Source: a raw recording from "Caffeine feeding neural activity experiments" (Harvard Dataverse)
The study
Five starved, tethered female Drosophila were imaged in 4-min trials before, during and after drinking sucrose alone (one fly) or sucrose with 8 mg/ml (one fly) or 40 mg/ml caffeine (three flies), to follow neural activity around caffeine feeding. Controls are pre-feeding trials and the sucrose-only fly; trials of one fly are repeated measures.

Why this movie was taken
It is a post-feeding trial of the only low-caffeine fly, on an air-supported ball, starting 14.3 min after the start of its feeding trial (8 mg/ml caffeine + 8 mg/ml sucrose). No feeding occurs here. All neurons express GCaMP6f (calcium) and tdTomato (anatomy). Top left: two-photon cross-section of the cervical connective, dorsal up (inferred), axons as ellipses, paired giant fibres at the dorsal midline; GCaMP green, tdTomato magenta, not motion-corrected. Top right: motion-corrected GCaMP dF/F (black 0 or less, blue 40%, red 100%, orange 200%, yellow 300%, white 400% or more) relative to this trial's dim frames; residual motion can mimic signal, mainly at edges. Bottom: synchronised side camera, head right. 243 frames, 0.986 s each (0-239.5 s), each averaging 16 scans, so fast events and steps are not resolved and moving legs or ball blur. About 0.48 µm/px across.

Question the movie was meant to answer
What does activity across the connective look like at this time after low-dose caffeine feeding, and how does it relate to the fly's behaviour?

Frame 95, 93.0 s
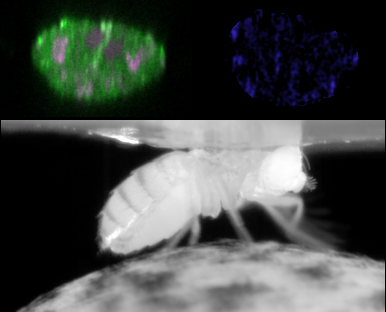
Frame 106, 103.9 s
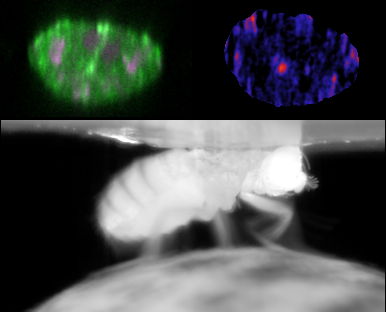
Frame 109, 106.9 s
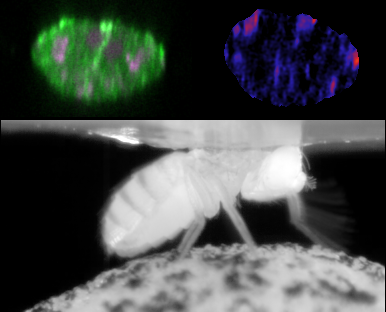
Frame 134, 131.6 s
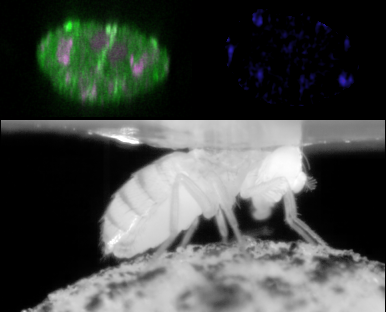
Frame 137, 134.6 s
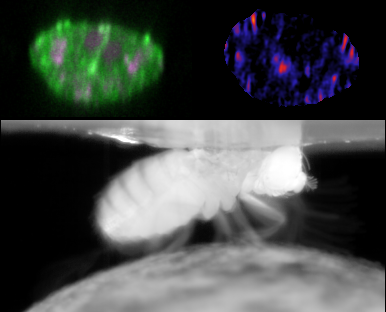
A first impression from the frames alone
The central focus may mark one mode of ball-turning movement, with forelegs drawn back under the head, and not walking in general. Seen: within one bout the ball blurs strongly at 101.9 s with the forelegs reaching forward and the focus weak. Two seconds later, at 103.9 s, the near foreleg is folded back under the head, the abdomen is lifted and the focus passes 100% dF/F. The same split recurs. Strong focus with a flexed or drawn-back near foreleg appears at 2.0, 14.8, 33.6, 122.7, 134.6, 184.1, 197.9 and 232.6 s. Weak focus with the ball turning and forelegs forward appears at 35.6, 40.6, 61.4, 88.1, 115.8 and 136.6 s. The split is imperfect: at 54.4 s the focus is strong with an unclear fold, and at 218.7 s it is weak with a fairly folded leg. At 93.0 and 95.0 s a foreleg is folded while the other legs stand and the focus is silent, so folding alone is not enough. Established: flies use separate descending pathways for forward walking, backward walking and turning. Inference: the focus could carry or report a retreat, pushing or struggling mode and be silent in ordinary forward walking. This would explain why neither ball motion nor abdominal curl predicted it well.

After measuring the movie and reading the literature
Midline nerve spot follows one moving posture
In one recording of one tethered fly, a small spot in the middle of the neck nerve bundle was usually bright when the fly moved with its forelegs tucked in and rear end lifted (45 of 60 one-second frames), and usually dimmer when it moved with the forelegs less tucked (13 of 61 bright); the cause is not known.

What failed comes first. The direction of ball turning is not an independent correlate of the spot: its link (rho 0.42, 63 frame pairs) vanishes once posture is controlled (0.14, inside the null). Foreleg tuck alone also loses significance once sideways and vertical shift of the image and the anatomical marker are controlled (0.15). What survives these controls is abdominal posture (0.41, null 0.30).

The observation itself stands in this movie. Among 121 moving frames the spot is strong in 45 of 60 with tucked forelegs and 13 of 61 without, and fold and spot rise together in 13 of 14 bouts. Amount of ball blur does not separate them (-0.11), although across rest and movement the spot follows motion strongly. The reader's statement that abdominal curl does not predict the spot is wrong; it is the better predictor here.

Could imaging or averaging make it? Green rises about 60% over weak moving frames while tdTomato rises about 5%, which speaks against shift alone. But the connective moves sideways with the spot (0.69), green saturates in 38 frames, and out-of-plane motion cannot be excluded. One-second averaging mixes postures and hides steps. The dF/F baseline is this trial's dim frames, but the registered raw channel agrees.

Repeats are limited. Of four other movies, one clearly shows the fold link (an unfed fly, without abdomen or direction link), one is mixed, and two do not. One of them gives the opposite direction sign. Position is the only basis for matching. Caffeine is not needed.

The reader's retreat idea has no support: fitted strong onsets are posterior in 5 of 5 cases, as in forward walking or pushing off. But 11 of 13 onsets are posterior and 11 of 11 ends anterior whatever the spot's strength, so direction follows bout phase. Pushing remains possible.

The source paper reports only walking-associated fluctuations and high-caffeine waves. The nearest known result is the dorsal moonwalker ascending neurons, active when flies push down on the ball (PMC6197219); ascending neurons for pushing and foreleg use are also known (PMC10076225). What remains new is a midline mid-depth spot tied to a pose, in one fly.

My commitment: a posture- or mode-linked axon signal (55%), probably of a known family. Ascending or descending, cause or report, and the pose element that matters are untested. The unaveraged video and imaging plus cell-type lines would decide.

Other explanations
1. Abdomen-posture or effort signal with fold as correlate (about 30%, a narrower form of the main reading). For: abdomen survives every control here. Against: in the unfed fly fold predicts and abdomen does not.

2. Push-down signal of the dMAN kind (about 20%, overlapping). For: posterior then anterior ball rotation; hindlegs stretched out in several viewed frames (not counted). Against: dMANs are a dorsal pair; this spot is midline, mid-depth.

3. Foreleg signal alone (about 7%). Against: 93-95 s, and loss after shift control.

4. Tissue shift or out-of-plane movement (about 12%). For: sideways shift correlates with focus at 0.69, more than with fold (0.43) or abdomen (0.48), and removes most of the fold link; tdTomato at the spot follows focus weakly in size but at rho 0.64. Against: green rises about 60% over weak moving frames, tdTomato about 5%; compact central spot; abdomen link remains after dx, dy and tdTomato control. Shift may itself be caused by posture, so the control may overcorrect.

5. General walking or speed: sharpness -0.11 among moving frames, against. But over the whole movie focus follows ball motion (-0.78), so it also is a movement signal.

6. Caffeine: not needed, since a similar fold link occurs in an unfed fly; not tested within this fly.

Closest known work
Nearest: PMC6197219 (opened). In the same cross-section, dMAN axons are active with bimodal anterior-posterior ball rotations when flies push down with all six legs; MDNs with backward walking; DNa01 with forward walking and turning. Same: a connective axon tied to one motor mode. Differs: identified bilateral cells, dMANs dorsal. Left as new: a midline mid-depth spot that separates tucked-foreleg, lifted-rear movement from foreleg-forward movement, in one fly.

PMC10076225 (opened): ascending neurons; MANs encode pushing and backward walking; foreleg ANs (SS42740) are active in walking, pushing and grooming; pushing often co-occurs with forward walking. No matching midline posture spot in the passages read.

PMC9605690 (opened): descending axons mapped by behaviour; walking axons dorsal, rest axons near giant fibres, weak speed encoding; backward walking not analysed.

PMC9411199 (opened): source paper, walking-related fluctuation only.

PMC7710706 (search result only, not opened): MDN circuits for backward walking.

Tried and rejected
Blur streak orientation: no clear link to the focus. Two-dimensional rotation replaced by a three-axis fit. Direction as an independent predictor: raw 0.42, 0.34 after bout phase, 0.14 after posture, 0.13 after both; mid-bout only, 25 posterior and 10 anterior pairs, rho 0.29, p 0.09, and with a looser threshold 33 and 12, rho 0.26. Fold after shift and tdTomato: lost. Abdomen in the unfed fly: none. Fold at rest is contaminated by proboscis and standing legs, so only moving frames were used. Order in time: abdomen and sharpness peak at lag 0; fold over the whole movie is low at all lags (0.12 at 0, 0.20 at one frame), so no order can be read.

